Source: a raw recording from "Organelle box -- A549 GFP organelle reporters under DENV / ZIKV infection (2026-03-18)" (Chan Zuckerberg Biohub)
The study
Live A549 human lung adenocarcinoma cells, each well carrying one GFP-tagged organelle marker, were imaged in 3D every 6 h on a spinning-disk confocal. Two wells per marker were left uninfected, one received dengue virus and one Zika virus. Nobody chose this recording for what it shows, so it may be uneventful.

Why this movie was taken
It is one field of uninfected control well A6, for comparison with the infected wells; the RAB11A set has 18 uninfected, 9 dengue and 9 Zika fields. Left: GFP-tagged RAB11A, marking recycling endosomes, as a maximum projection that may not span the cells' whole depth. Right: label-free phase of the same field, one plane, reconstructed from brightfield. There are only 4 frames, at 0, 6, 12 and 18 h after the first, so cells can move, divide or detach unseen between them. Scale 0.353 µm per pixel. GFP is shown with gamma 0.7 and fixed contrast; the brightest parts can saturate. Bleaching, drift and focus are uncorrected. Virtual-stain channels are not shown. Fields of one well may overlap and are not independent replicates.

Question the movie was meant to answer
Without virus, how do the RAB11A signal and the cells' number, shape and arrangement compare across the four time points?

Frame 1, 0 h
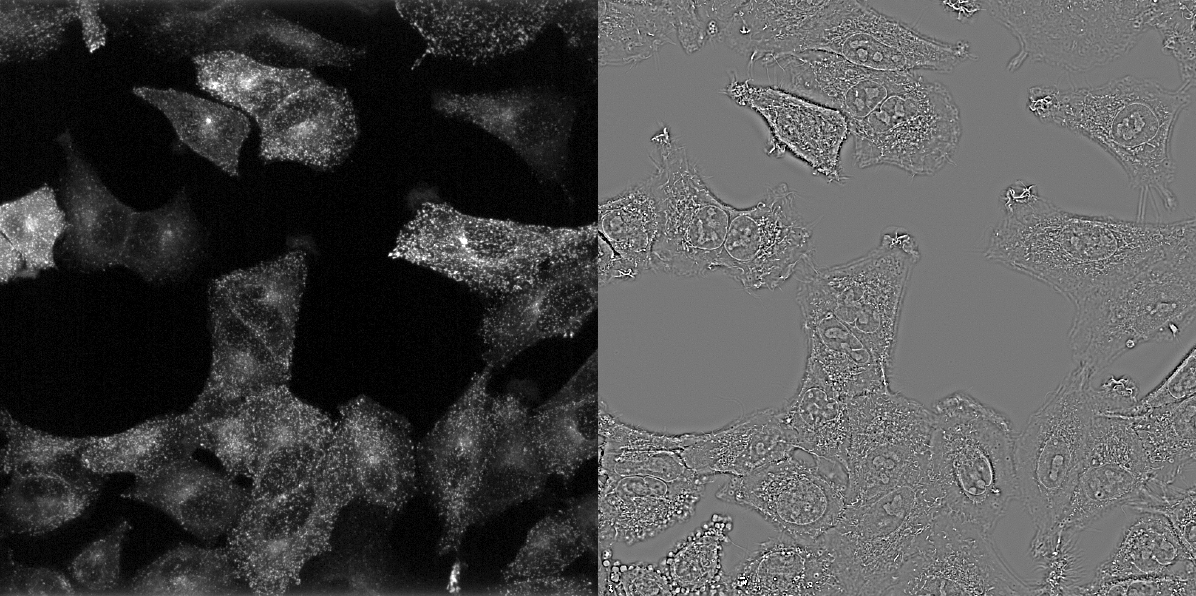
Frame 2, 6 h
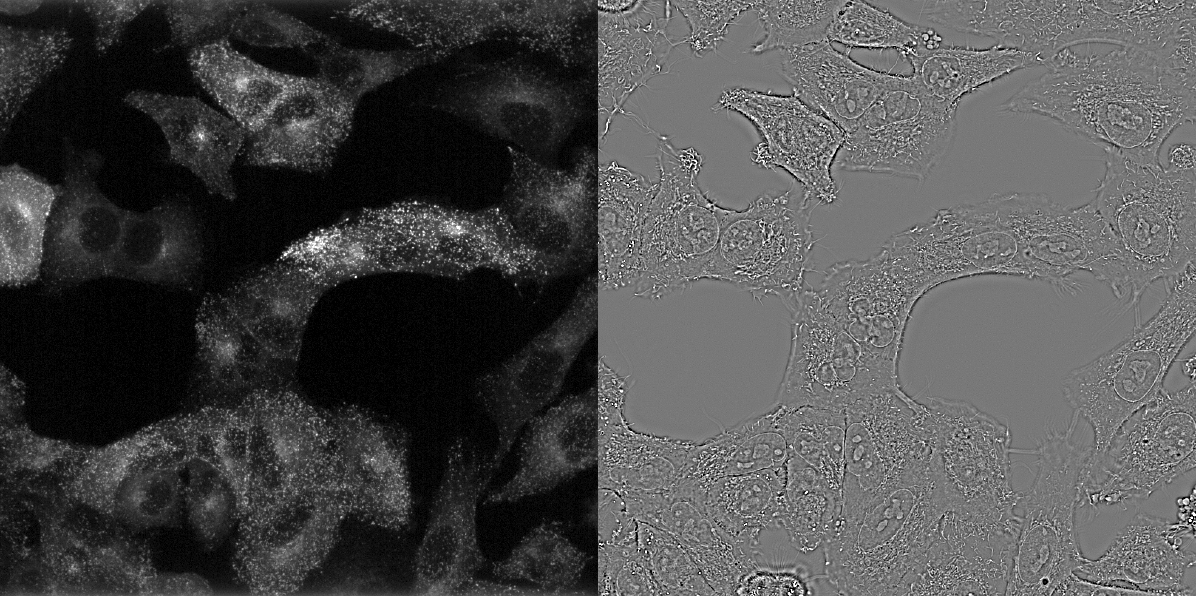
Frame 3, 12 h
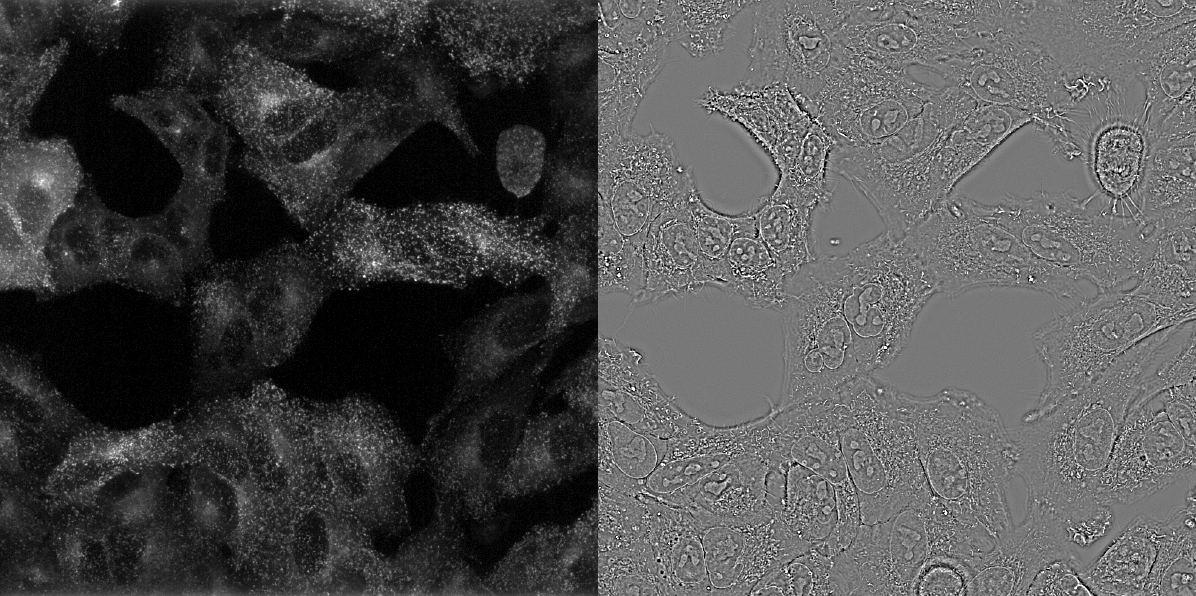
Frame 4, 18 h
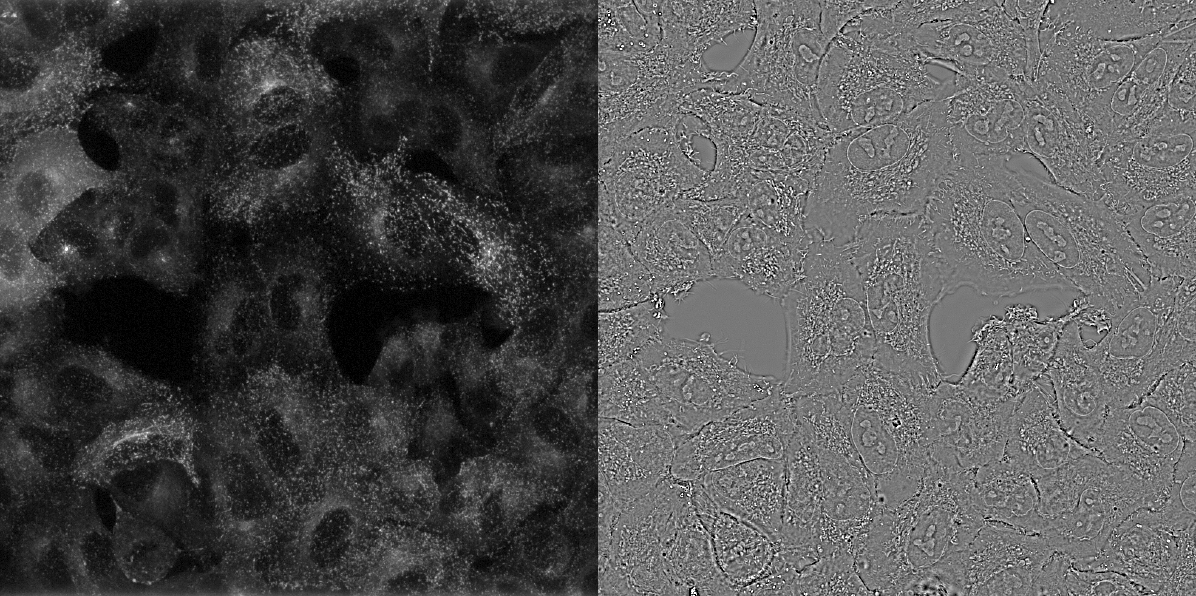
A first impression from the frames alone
Bright RAB11A puncta thin out much faster than the total signal as the layer closes. Seen and measured in the earlier notes: bright puncta per cell area fall to less than half over 18 h, while mean cell signal falls only about a fifth. Other uninfected fields, from both control wells, also lose bright puncta. Pure bleaching scales all signal together, so it need not produce this mismatch, although fixed thresholds can exaggerate the loss of dim puncta. Inference: besides bleaching or focus drift, RAB11A may shift from large carriers to smaller ones or to cytosol as cells lose free edges and spread less actively. If so, crowding sets the size of the recycling pool, and infected wells must be matched for density.

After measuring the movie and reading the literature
Lost bright RAB11A dots: largely a threshold effect
Bright recycling-endosome dots do become rarer over 18 h in uninfected cells, but in this field about two-thirds of the drop is what even dimming below a fixed cut-off would give, leaving a small loss of contrast whose cause is untested and which is not shown to come from crowding.

RAB11A marks recycling endosomes, seen here as pixel-sized dots on a diffuse background. The first reader saw bright dots thin out faster than total signal as the layer closes, and suggested that crowding reshapes the recycling pool.

The count is right. With display gamma undone, dots above a fixed contrast fall to 32% by 18 h while mean signal per cell area falls to 72%. The mismatch exceeds sampling error in 6 of 6 movies, in four wells, infected or not.

Much of it needs no biology. Dots have a steep brightness distribution, so even dimming drops many below a cut-off. In the main field this predicts 62% of the log loss. Across movies the share is 35-80%, and it is the larger part in 3 of 6. Scaling to median diffuse signal explains less. What remains is clear in 3 of 6 movies, borderline in the main one and absent within error in both B6 fields.

Against local diffuse signal, dot density goes 79.6, 69.2, 77.3, 63.6, not a halving. Weakening dots by 30% artificially cuts that count by nearly half, so a large true loss would have shown. Of four hand-followed groups, the bright pair named in the finding gains contrast, two are flat and the large patch falls.

The residual looks like an added flat background of 5-15% of the mean, which fits the counts closely though not every scale band. It does not look like blur, which would erase fine detail first. A flat background could be out-of-focus light, a maximum projection through taller cells, or RAB11A truly becoming more diffuse. The projected, bleach-uncorrected images could have produced all of it, and cannot separate these.

Crowding was tested within single frames. Dots stand out slightly more near free edges, but the interval includes zero at one exclusion distance, and thin edges predict this. Adjusting for edge distance leaves a 7-11% loss with time. A nearly closed field shows a residual while two closing fields do not. Density is therefore not shown to be the cause, nor excluded as a minor one.

The cause of dimming is untested. Whole-field GFP holds or rises in 6 of 6 movies by 18 h, so bleaching alone is not enough. Full-depth stacks, cell counts and wells of different density filmed at one hour are needed.

The record has no such measurement and no paper. The nearest paper opened already warns that dimming distorts such estimates. For infected wells, score dots against each cell's own diffuse signal.

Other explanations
1. Crowding or lost free edge moves RAB11A to small carriers or cytosol (about 12%). For: residual contrast loss in 3 of 6 movies beyond sampling; a flat diffuse gain fits; pooled over 24 field-frames, diffuse-matched contrast is higher near free edges (slope -0.070, 95% -0.091 to -0.046), still negative with tiles under 8 or 16 µm dropped, but interval includes zero at 12 µm. Against: thin edges predict the same gradient; distance-adjusted time loss at 18 h remains 7-11%; nearly closed A6_7 has a clear residual while two closing B6 fields do not; coverage coefficient changes sign between models; the bright pair rises.
2. Out-of-focus haze or projection over thicker cells as main cause of the residual (about 50%). For: flat-haze fit in 6 of 6. Against: not independently measured.
3. Defocus blur as main cause (about 10%). Against, and a correction to my earlier draft: blur strong enough to match would cut the finest band most (0.69-0.70 in A6_5, ZIKV_0 and DENV_5) and spare coarse ones (about 0.93), but the observed bands fall alike or more at coarse scales (main 0.84, 0.81, 0.74, 0.79).
4. Changed cell mix in the field contributes (about 40%). Against as sole cause: followed groups dim too.
5. Uniform bleaching alone (about 8%). Against: contrast falls and field GFP does not.
6. Infection: not needed, since 4 of 4 uninfected fields show the mismatch.

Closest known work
Nearest: PMC7871415 (passages opened), bleach correction. It says that attenuated signal makes protein amounts and boundaries hard to estimate even when protein density is unchanged, and that relocation or spreading complicates correction. Same principle; not RAB11A or puncta counts.
PMC8287908 (passages opened), deepBlink: threshold-based spot detection needs image-by-image adjustment and is not always reproducible. Same caution; smFISH and SunTag spots.
PMC12918956 (passages opened): EEA1 early endosomes rise when mitochondrial pyruvate import is inhibited in a crowding study. Different marker and a perturbation.
PMC5739595 (abstract opening only): RCP recycling in A549 motility; no density-dependent RAB11A puncta.
Left as new: only the size of the effect in this dataset. No paper plotting RAB11A puncta against confluence was found, in a search of titles and abstracts.

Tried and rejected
Spot width as carrier size: at pixel limit. Coverage as predictor: unstable sign. Saturation: too rare. Half-pixel blur, offered in my first draft as sufficient: rejected by the scale bands. "Most of the loss in every movie is dimming", implied in my first draft: rejected, it holds in 3 of 6. Flat haze also does not match the coarse bands exactly in A6_5, B6_5, B6_1 and DENV_5, where they fall further (0.74-0.87 observed against 0.83-0.94), nor in A6_7, where they fall less (0.93-0.98 against 0.89). One test run returned no output and was repeated in lighter form. No cell counts were made.

